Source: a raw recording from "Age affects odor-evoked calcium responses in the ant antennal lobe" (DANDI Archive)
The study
The authors image calcium in the antennal lobe of living clonal raider ants (Ooceraea biroi) of two ages, about two weeks (nurse-like) and two months (forager-like), while giving general odorants, alarm pheromones or paraffin oil solvent.

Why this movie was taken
It is one of many recordings collected to compare odour coding between ages, not chosen for what it shows. This is a 60-day-old worker given 48% 3-hexanone, a general odorant, triggered from 2.4 to 7.4 s. GCaMP6s (brighter when calcium rises) is in Orco-positive olfactory sensory neurons, whose axons end in the glomeruli. Right antennal lobe; up is lateral, right is anterior, though the picture may be rotated or mirrored. Top row: mean of 4 planes 25-70 µm deep; bottom: 4 planes 85-130 µm. Left: fluorescence; right: change from the mean of the first 3 volumes (dark grey none, brighter a rise, black a fall). 40 volumes, 1.21 s apart, 0 to 47.18 s; 0.385 µm per pixel. Only 8 of 33 planes are used, so some glomeruli are missed. Planes are aligned in x and y only; depth shifts can cause flicker or mottling, and bleaching slow dimming.

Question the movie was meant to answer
Does fluorescence in the antennal lobe of this older ant change around the 3-hexanone stimulus, and if so where, when and for how long?

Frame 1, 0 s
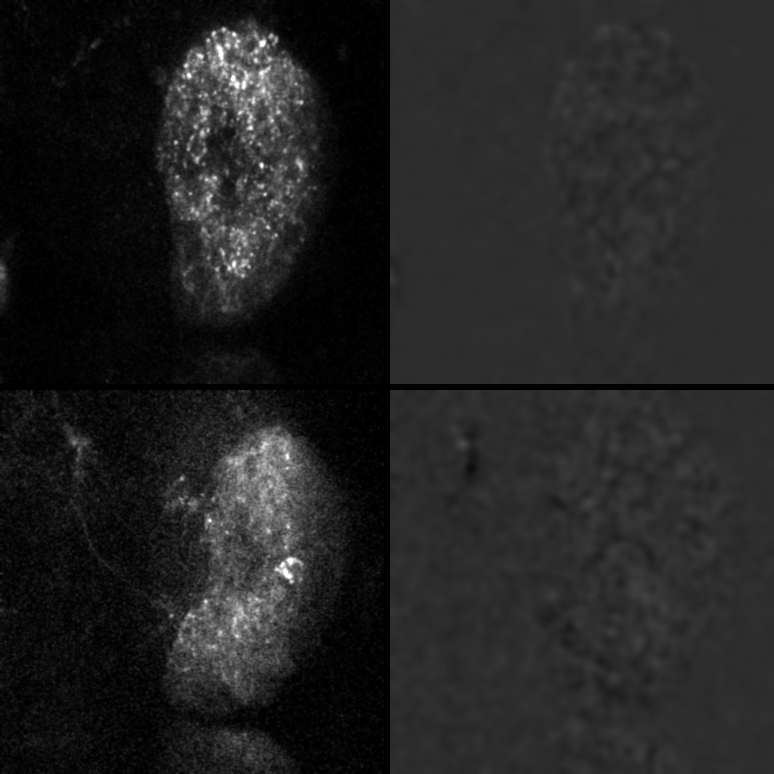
The antennal lobe is the ant's first odour-processing centre, and here we are watching its input. Each olfactory sensory neuron in the antenna pairs an odorant receptor with the co-receptor Orco. In ants, as in other insects, axons of neurons sharing a receptor generally converge on one glomerulus, where they contact projection neurons and local interneurons. Odour binding depolarises the neurons, spikes reach the terminals and calcium enters, so brighter GCaMP6s means more sensory input to that glomerulus. The experiment asks which glomeruli 3-hexanone recruits in this two-month-old worker, and for how long.

The odour is still 2.4 s away, so the lobe is at rest. Sensory axons fill the shallow neuropil with bright points, probably terminals or axon segments rich in sensor, around a dimmer interior that probably holds fewer labelled axons. Deeper, labelling is more diffuse, except for a small bright C at the anterior edge, about 10 µm across, whose axons wrap the posterior side of a dimmer core. That could be high resting calcium or simply more sensor; it is not evidence of a response. Medially, across a dark gap, lies more labelled neuropil, probably the edge of the left lobe. The change maps are nearly flat, as expected because this volume helps define the baseline. A paired light and dark mark on a thin labelled process outside the lobe suggests slight movement rather than calcium.

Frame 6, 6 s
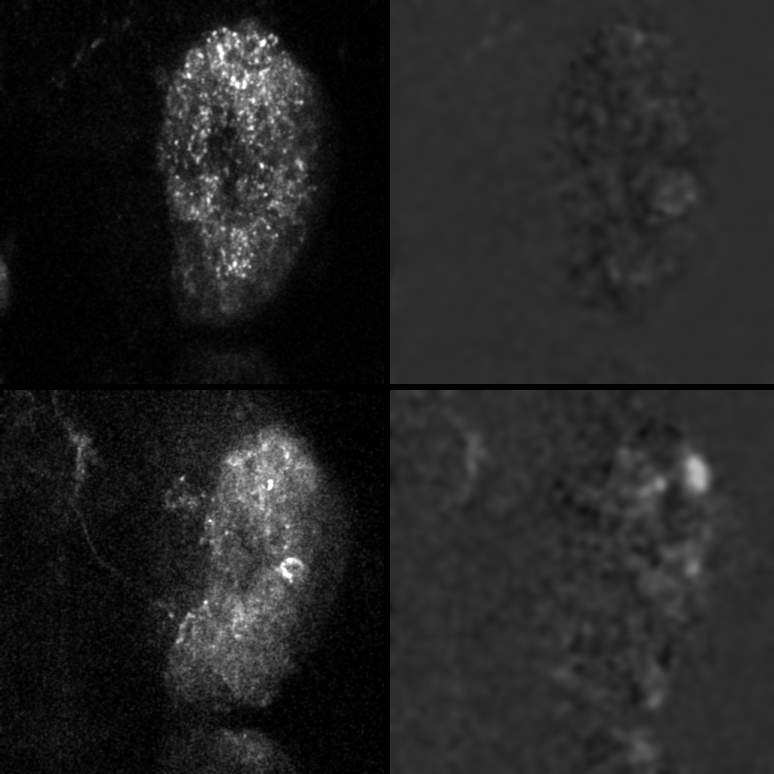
Sensory input has begun to reach a few sites in the lobe while most of it stays quiet, as expected if 3-hexanone activates only some receptor types. Calcium starts to rise between 3.6 and 4.8 s, within 2.4 s of the trigger, in a compact, glomerulus-sized spot (about 10 µm) at the deep lobe's lateral-anterior margin. By 6 s it is up by about 70%, while a rounder, weaker patch that was barely detectable at 4.8 s has emerged on the anterior side of the shallow neuropil. Both grow in place over successive volumes, supporting odour-evoked terminal calcium. The lag probably combines odour delivery with GCaMP6s's slow rise.

Fainter rises of about 10-35% appear at 6 s in the lateral neuropil, near the medial end, in the neuropil across the medial gap, probably the left lobe, and in the dim anterior half of the C-shaped structure, whose bright posterior half barely changes. They are one volume old and so provisional, and the process outside the lobe brightens too, which suggests slight movement in depth. The slight, mottled dimming of the shallow lobe could be bleaching or movement, so it does not demonstrate inhibition.

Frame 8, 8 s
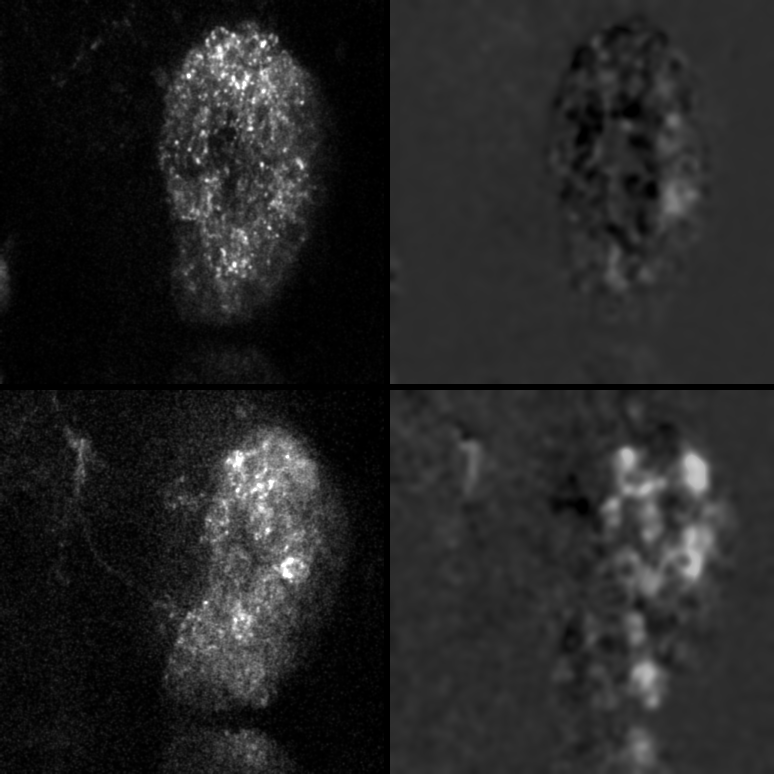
Sensory input now reaches much more of the deep lobe. The first lateral-anterior site keeps climbing to about double its resting fluorescence at 8 s, about a second after the nominal odour offset. By 7 s, calcium has also risen in patches in the lateral neuropil, along the anterior margin and toward the medial end, and by 8 s the lateral and medial patches are up by some 65-75%, not far behind. The neuropil across the medial gap brightens with them; if it is the left lobe, both antennae are probably smelling the odour. All were faintly present at 6 s and grew in place, so they are more credible than before. Weaker-responding receptor types may be crossing detection later as odour accumulates at the antenna; residual odour and slow calcium and sensor decay could outlast the trigger.

The dim anterior half of the C also nearly doubles by 8 s, closing it into a ring, while its bright half gains far less, although clipping there could hide part of a rise. In the shallow lobe the anterior patch strengthens, a fainter patch lateral to it appears at 7 s, and a small medial patch joins them. Their surroundings darken abruptly between 7 and 8 s, as the process outside the lobe changes shape. A depth shift fits better than widespread inhibition, so part of the deep rise at 8 s may be axons moving into view.

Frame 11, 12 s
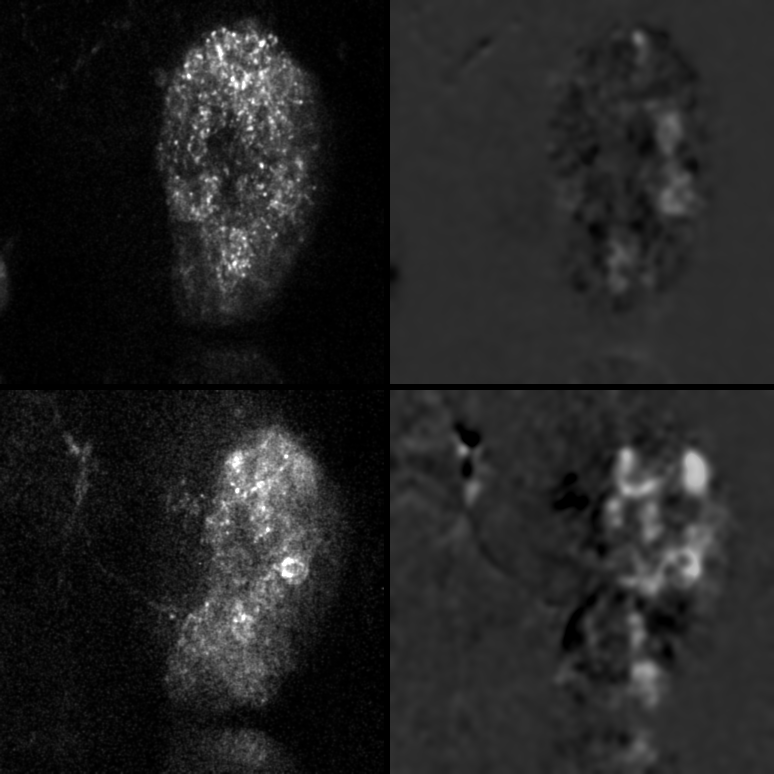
Sensory input peaks at about 10 s, after the nominal offset, and then starts to recover at different rates. The lateral-anterior glomerular site more than doubles its resting fluorescence at 10 s and has lost only about a tenth of that rise by 12 s, almost 5 s after offset. The lateral patch, nearly as strong in the change map at 10 s, loses more than a third of its rise within one volume; the medial patch loses about a third and the neuropil across the medial gap more than half by 12 s. Such a plateau at the lateral-anterior site is probably too sustained for GCaMP6s decay alone, so lingering odour or continued receptor-neuron firing may still be bringing calcium into its terminals, while receptor types feeding the other sites shut off sooner.

In the shallow lobe, the anterior patch and the one lateral to it are both distinct at 10-11 s; the second, which began about a volume after the first, halves by 12-13 s. The small medial patch persists. The broad darkening around them eases by 10 s, favouring movement over sustained inhibition. At 12 s the deep lobe gains a dark posterior-medial rim, and the outside process breaks into light and dark segments. Renewed movement could therefore exaggerate some of the falls.

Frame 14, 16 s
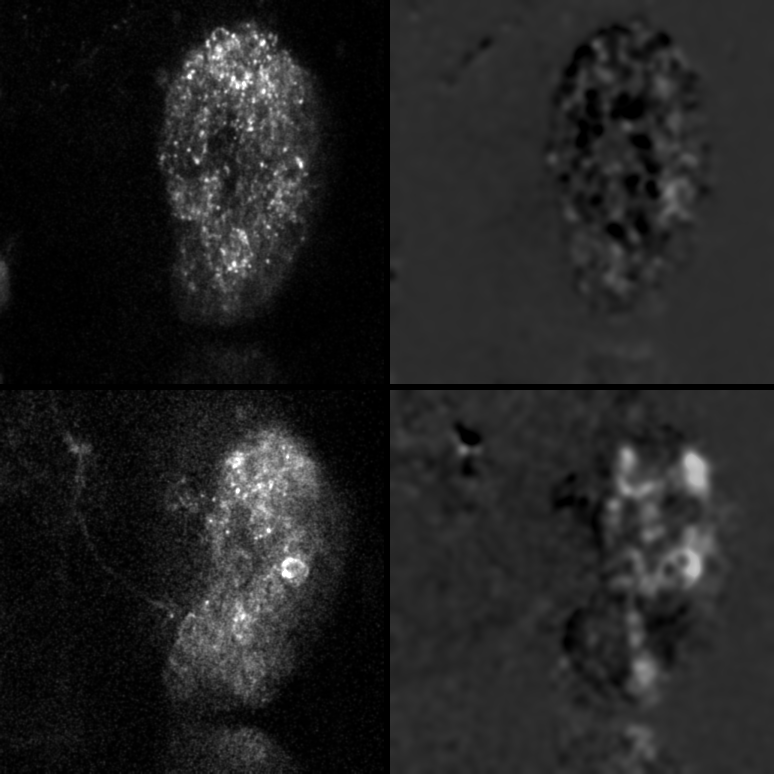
Sensory input to the deep lobe is holding for longer than the odour pulse, with only slight further recovery. The lateral-anterior glomerular site keeps its place and shape and dims only a little by 16 s, about 8 s after nominal offset. The anterior half of the ring is as raised as it has been, at about twice its resting level, while its posterior half shows a much smaller rise. The lateral and medial patches hold at roughly half of their peak rise, so their early fall has given way to a slow phase. They persist while the outside process keeps changing, so movement alone is a poor explanation. Receptor neurons are probably still firing, perhaps because 3-hexanone lingers at the antenna or its receptors deactivate slowly; this movie cannot separate the two. The neuropil across the medial gap keeps fading.

Shallow input is less secure. The more lateral anterior patch has largely faded by 15 s, the first weakens by 16 s, and the small medial patch that accompanied them is still faintly raised. Dark mottling returns around all three, so a depth shift could contribute as much as falling calcium, and inhibition is not shown.

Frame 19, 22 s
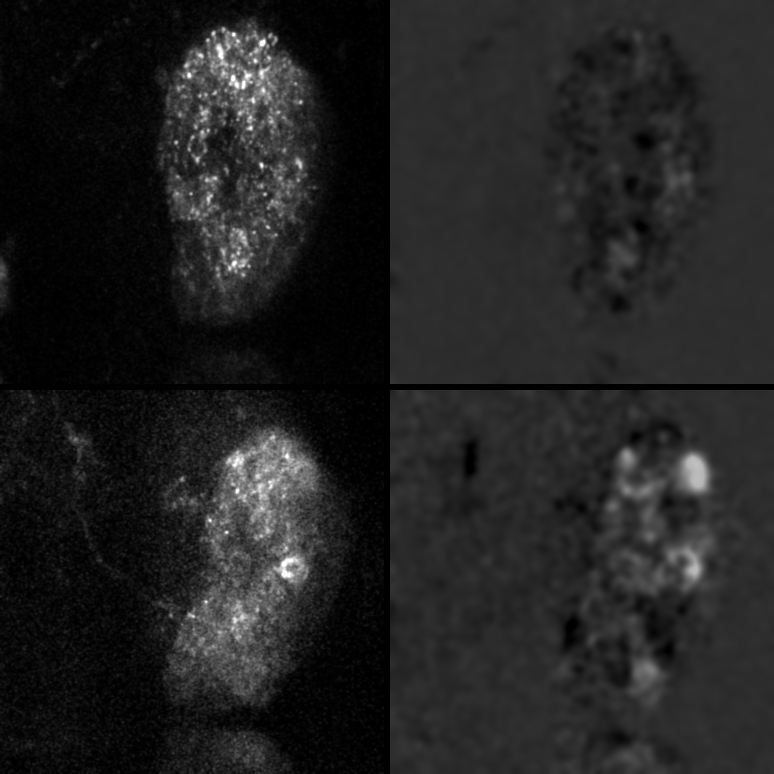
Sensory input is now recovering unevenly across the deep lobe. The lateral-anterior glomerular site shows almost no further decline by 22 s, about 14 s after nominal offset, while the central, lateral and medial patches and the anterior ring dim gradually. The medial patch persists weakly, but the streak leading to it fades almost to baseline, and the neuropil across the medial gap is close to baseline too. Receptor neurons feeding the lateral-anterior site are probably more sensitive to residual 3-hexanone or slower to stop firing than the rest.

Shallow mottling eases abruptly between 17 and 18 s, too fast and widespread for a coordinated calcium recovery, so the brain has probably moved back closer to its baseline depth. That supports the earlier doubt about inhibition, but also means some deep fading could be lost movement artefact. The first shallow anterior patch remains, faintly. A weak medial shallow patch over a cluster of bright terminals, about 10 µm lateral to the brief patch seen during the odour response, becomes clearer by 21-22 s; so late and faint, it is not yet a convincing response.

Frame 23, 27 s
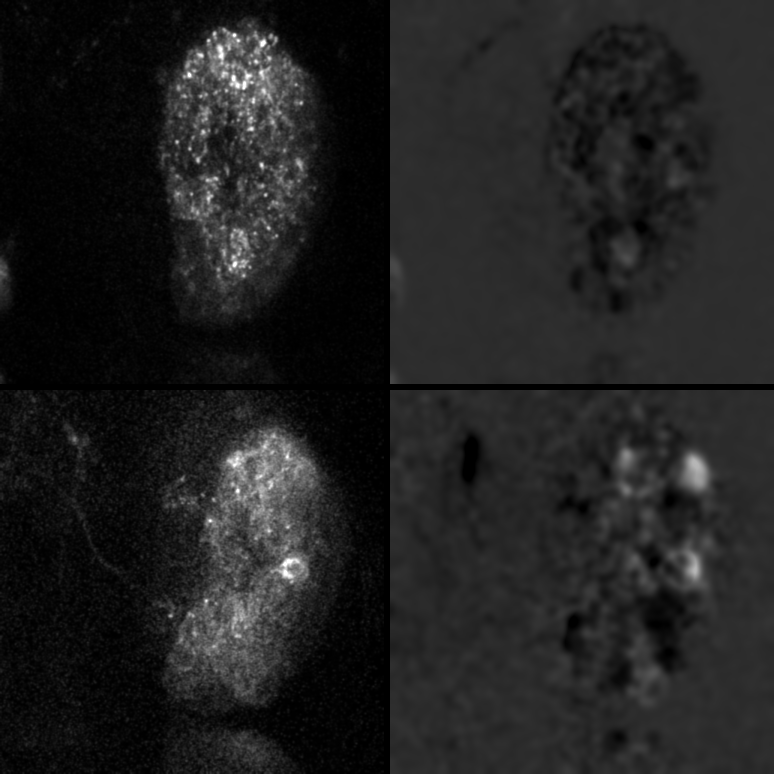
Sensory input to the deep lobe keeps falling unevenly, and now even the strongest site is clearly recovering. The lateral-anterior glomerular site holds through 23 s, then loses about a fifth of its remaining rise, nearly all of it in the next volume, and stays there to 27 s, about 19 s after nominal offset. So sudden a step at one site suggests that movement adds to a slower fall in calcium. Central patches posterior to the anterior ring break up and fade faster, the medial patch shrinks to a faint remnant, and the neuropil across the medial gap is back at baseline. The site in the lateral neuropil and the anterior half of the ring remain elevated, though weaker. Probably only the more sensitive or slowly deactivating receptor neurons are still driving their terminals, perhaps on residual 3-hexanone.

In the shallow lobe, the first anterior patch has vanished, while the late medial patch stays in place even as darkening returns around it. That persistence makes it more than flicker, but its late onset and its position over already bright terminals leave a depth shift as likely as odour-evoked calcium. The outside process also darkens, so movement or bleaching may exaggerate the decline.

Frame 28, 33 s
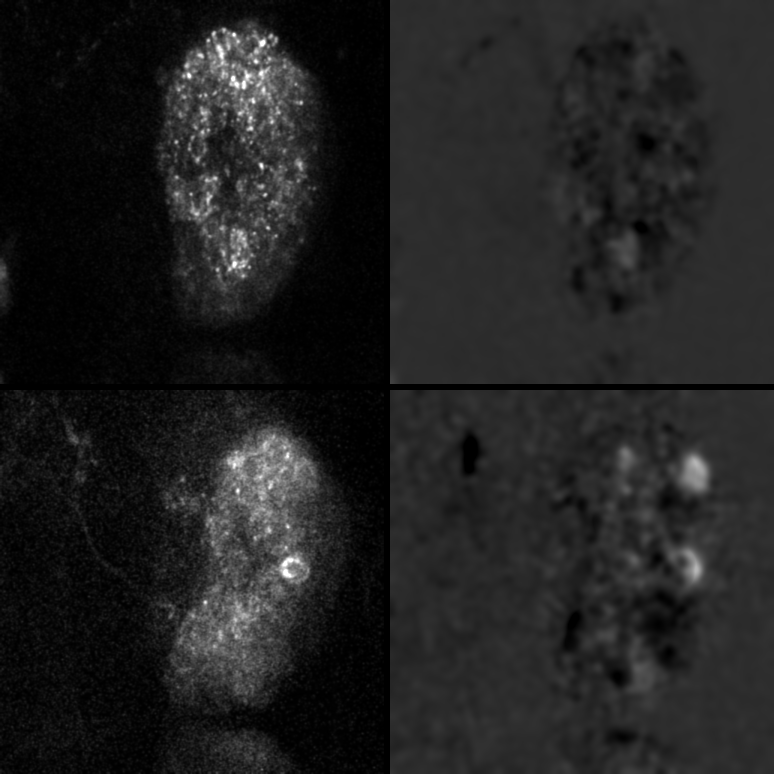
Sensory input is confined ever more to a few deep sites, and recovery there has become very slow. The lateral-anterior glomerular site keeps its position and hardly dims from its 27 s level by 33 s, about 25 s after nominal offset, while the site in the lateral neuropil shrinks further. The medial patch remains weak but does not disappear, so it has not clearly recovered. Lingering 3-hexanone or slow receptor deactivation probably still drives the remaining terminals.

The rise at the anterior ring hugs its anterior side as a crescent. That side was the dim half at rest, and it is still raised by about two thirds, much like the lateral-anterior site, so its terminals are probably still receiving input too. A depth shift of so bright a neighbour could contribute, but sideways drift is too small to explain it.

The shallow lobe mottles strongly at 28 s and settles by 29 s, too brief and widespread for odour-driven calcium, so it is probably a twitch. The lateral-anterior site brightens and dims back with it, which shows how much movement alone can add. The medial shallow patch survives the twitch, ruling out single-volume flicker but not slow drift.

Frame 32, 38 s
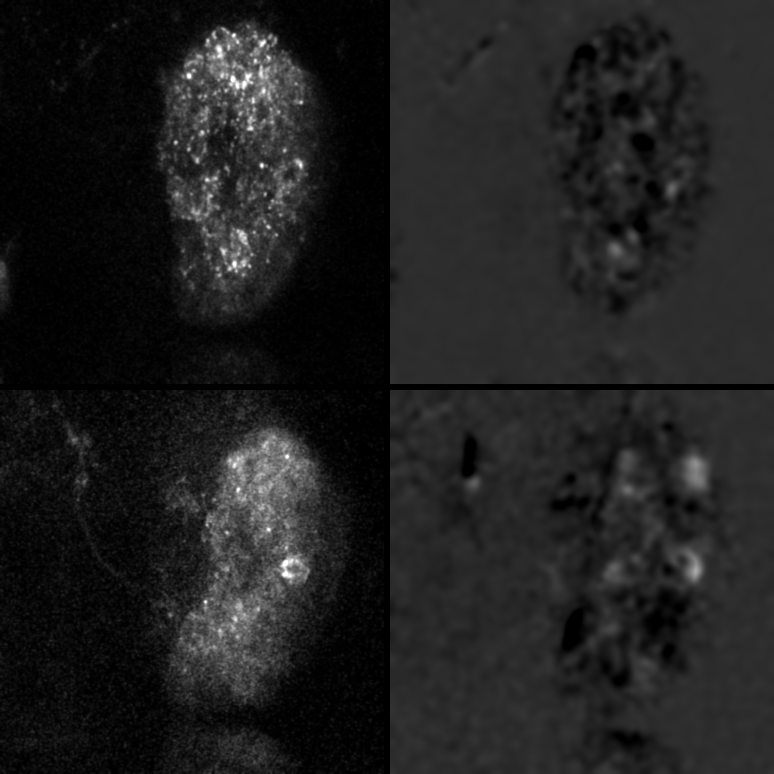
Recovery continues in the deep lobe, but movement now rivals the remaining sensory signal. The lateral-anterior glomerular site keeps its place and loses about a third of its remaining rise between 33 and 38 s, about 30 s after nominal offset; its receptor neurons are probably still weakly driven. The anterior half of the ring falls more gently. The medial patch is now barely distinguishable, which fits slow recovery there, while the lateral neuropil site stays weak and changes shape from volume to volume.

A small patch of central neuropil posterior to the ring brightens at 34-35 s and stays up through 38 s. It showed little response during the odour, so renewed receptor firing is unlikely. A depth shift fits better, because nearby neuropil darkens and the outside process gains a light mark beside its dark one.

In the shallow lobe, mottling strengthens at 36 s, a small light spot emerges along the anterior side, and the medial patch breaks into fragments. That weakens the case for the medial patch as a calcium response and favours drift.

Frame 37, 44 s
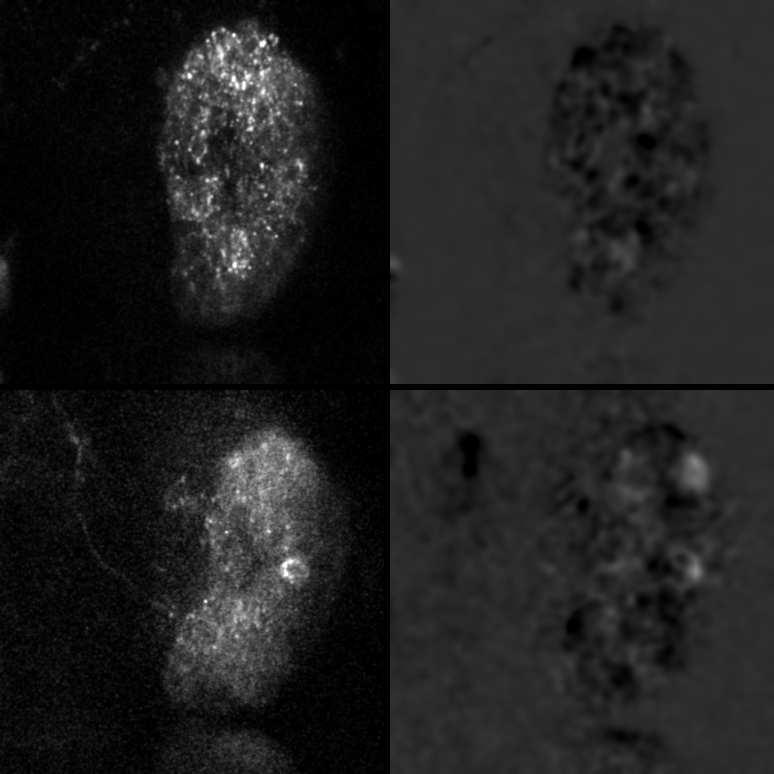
Sensory input now persists convincingly at only two small deep sites, while the other rises have faded towards the level of movement. The lateral-anterior glomerular site keeps its place and shape through 44 s, about 36 s after nominal offset, and is only slightly dimmer than at 38 s, with about a third of its peak rise left. The anterior half of the ring weakens too but stays raised by nearly half. These terminals have probably not returned to resting calcium, although a lasting depth offset could now add to the difference from baseline.

The central patch posterior to the ring and the medial patch are both brighter at 39 s, then largely fade by 42-44 s. The outside process changes at the same moment, so a brief depth shift explains this better than renewed receptor firing, and the medial patch's earlier dimming was not clean evidence of recovery. The lateral neuropil site is close to baseline.

As shallow mottling eases at 41-42 s, the medial patch becomes coherent again, so its fragmentation at 38 s was probably movement; its origin remains unresolved. The anterior spot fades.

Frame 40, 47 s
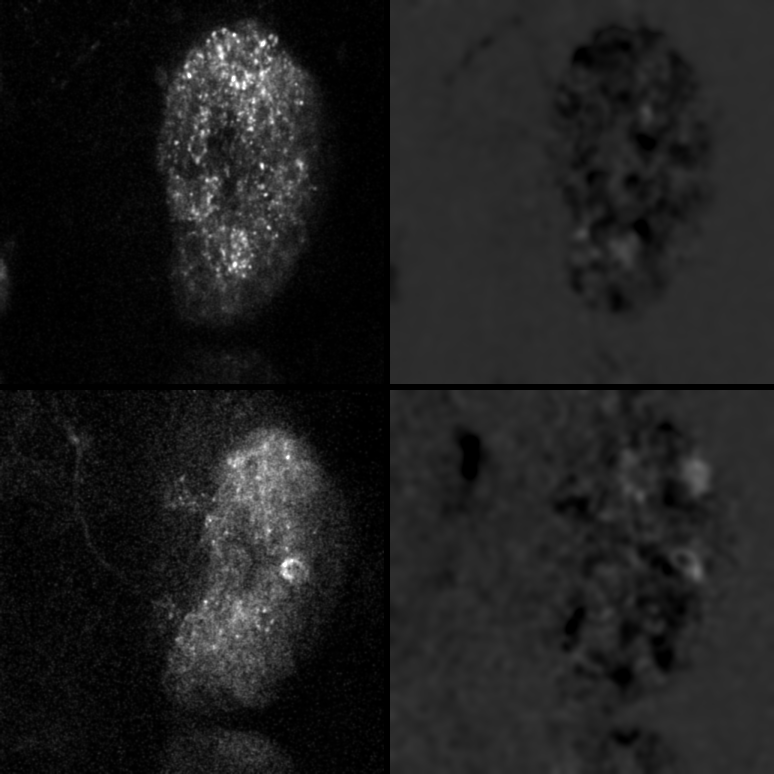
Recovery is still incomplete when the recording ends. The lateral-anterior glomerular site dims more clearly by 47 s but stays about a quarter above baseline, almost 40 s after nominal offset, and the anterior half of the ring has fallen to about the same level. Their steady positions and gradual falls still fit slowly waning receptor-neuron drive, with the usual ambiguity between residual 3-hexanone and slow deactivation. A lasting depth offset may contribute, since the outside process remains dark, so rises this small no longer prove raised calcium.

Other deep rises are now hard to separate from movement. The lateral neuropil site is weak and patchy, and a medial spot appears at 46 s then largely fades amid spreading dark patches, too brief to count as renewed input. The shallow medial patch persists faintly, its origin unresolved.

Overall, this worker shows one early, long-lasting deep response detectable from about 4.8 s, a similarly long one in the anterior half of the ring, lateral and medial deep responses that came close to the first at 10 s but faded sooner, a brief one in the neuropil across the medial gap, and modest shallow responses. Without a solvent trial here, odour specificity is not shown.

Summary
Olfactory sensory neurons carry odour information from the antenna to glomeruli in the antennal lobe, and GCaMP6s reports calcium in their terminals. At rest (0 s) the lobe was steady. Between 3.6 and 4.8 s calcium began to rise at a glomerulus-sized deep lateral-anterior site, and a weaker shallow anterior patch had emerged by 6 s. By 7-8 s deep rises had also appeared in the lateral neuropil, medially, in the dim half of the anterior C-shaped structure, and in neuropil across the medial gap, probably the left lobe. Most sites peaked near 10 s, after the odour.

Recovery was slow and uneven. The lateral-anterior site more than doubled its resting fluorescence at 10 s, kept about four fifths of that rise at 22 s, half at about 34 s and a quarter at 47 s. Lateral and medial sites had nearly matched it in the change map at 10 s but lost a third or more of their rise by 12 s, and the site across the gap was back at baseline by 27 s. The shallow anterior patch had gone by 27 s. Lingering odour or slow receptor deactivation probably sustained the input. Shallow darkening came and went with movement or bleaching, so it does not show inhibition.

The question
Largely answered. Yes, fluorescence changes around the stimulus, first and longest at the deep lateral-anterior site: absent at 0 s, rising from 4.8 s, strong at 12 and 22 s, weaker at 38 s and small at 47 s. The anterior half of the ring followed a similar course. Lateral, central and medial deep sites rose by 6-8 s, peaked near 10 s and largely faded by 38-47 s. Shallow responses were modest. A second 3-hexanone trial in the same ant showed deep rises at the same sites, peaking at about 10-12 s; an ethylpyrazine trial in this ant showed no such onset, only a slow creep at the lateral-anterior site. Movement alone therefore does not explain the deep pattern, but without solvent, odour specificity is not proven. The late residue is less secure: it had nearly gone by 47 s in the repeat, and the ethylpyrazine creep was as large. Depth shifts and omitted planes leave the number of responding glomeruli and exact end times open.

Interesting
1. Sites that were nearly equal at 10 s parted within seconds, and the lateral-anterior terminals stayed raised for about 30 s after offset. Receptor types probably differ in sensitivity to residual 3-hexanone or in deactivation. In flies, strong odour pulses leave sensory neurons firing for several seconds, and presynaptic GABA receptors shorten this at the terminals (PMC4994068), so site-specific inhibition is another candidate. The persistence is fairly sure, its cause is not. Measuring odour at the antenna, varying dose and blocking GABA receptors would separate these.

2. The anterior structure was a bright C around a dim core at rest. Its dim anterior half doubled while the bright half rose far less, closing the ring. Perhaps two axon bundles share one small glomerulus and only one is driven, or the bright half holds trapped or saturated sensor; display clipping there hides part of any rise. Moderately sure; unclipped data through all 33 planes would help.

3. A faint shallow medial patch appeared only from about 20 s and stayed. A slow rise at a matching position came in the repeat but not with ethylpyrazine, so it may be a slow response rather than drift. Low confidence; solvent trials with a calcium-insensitive marker would decide.

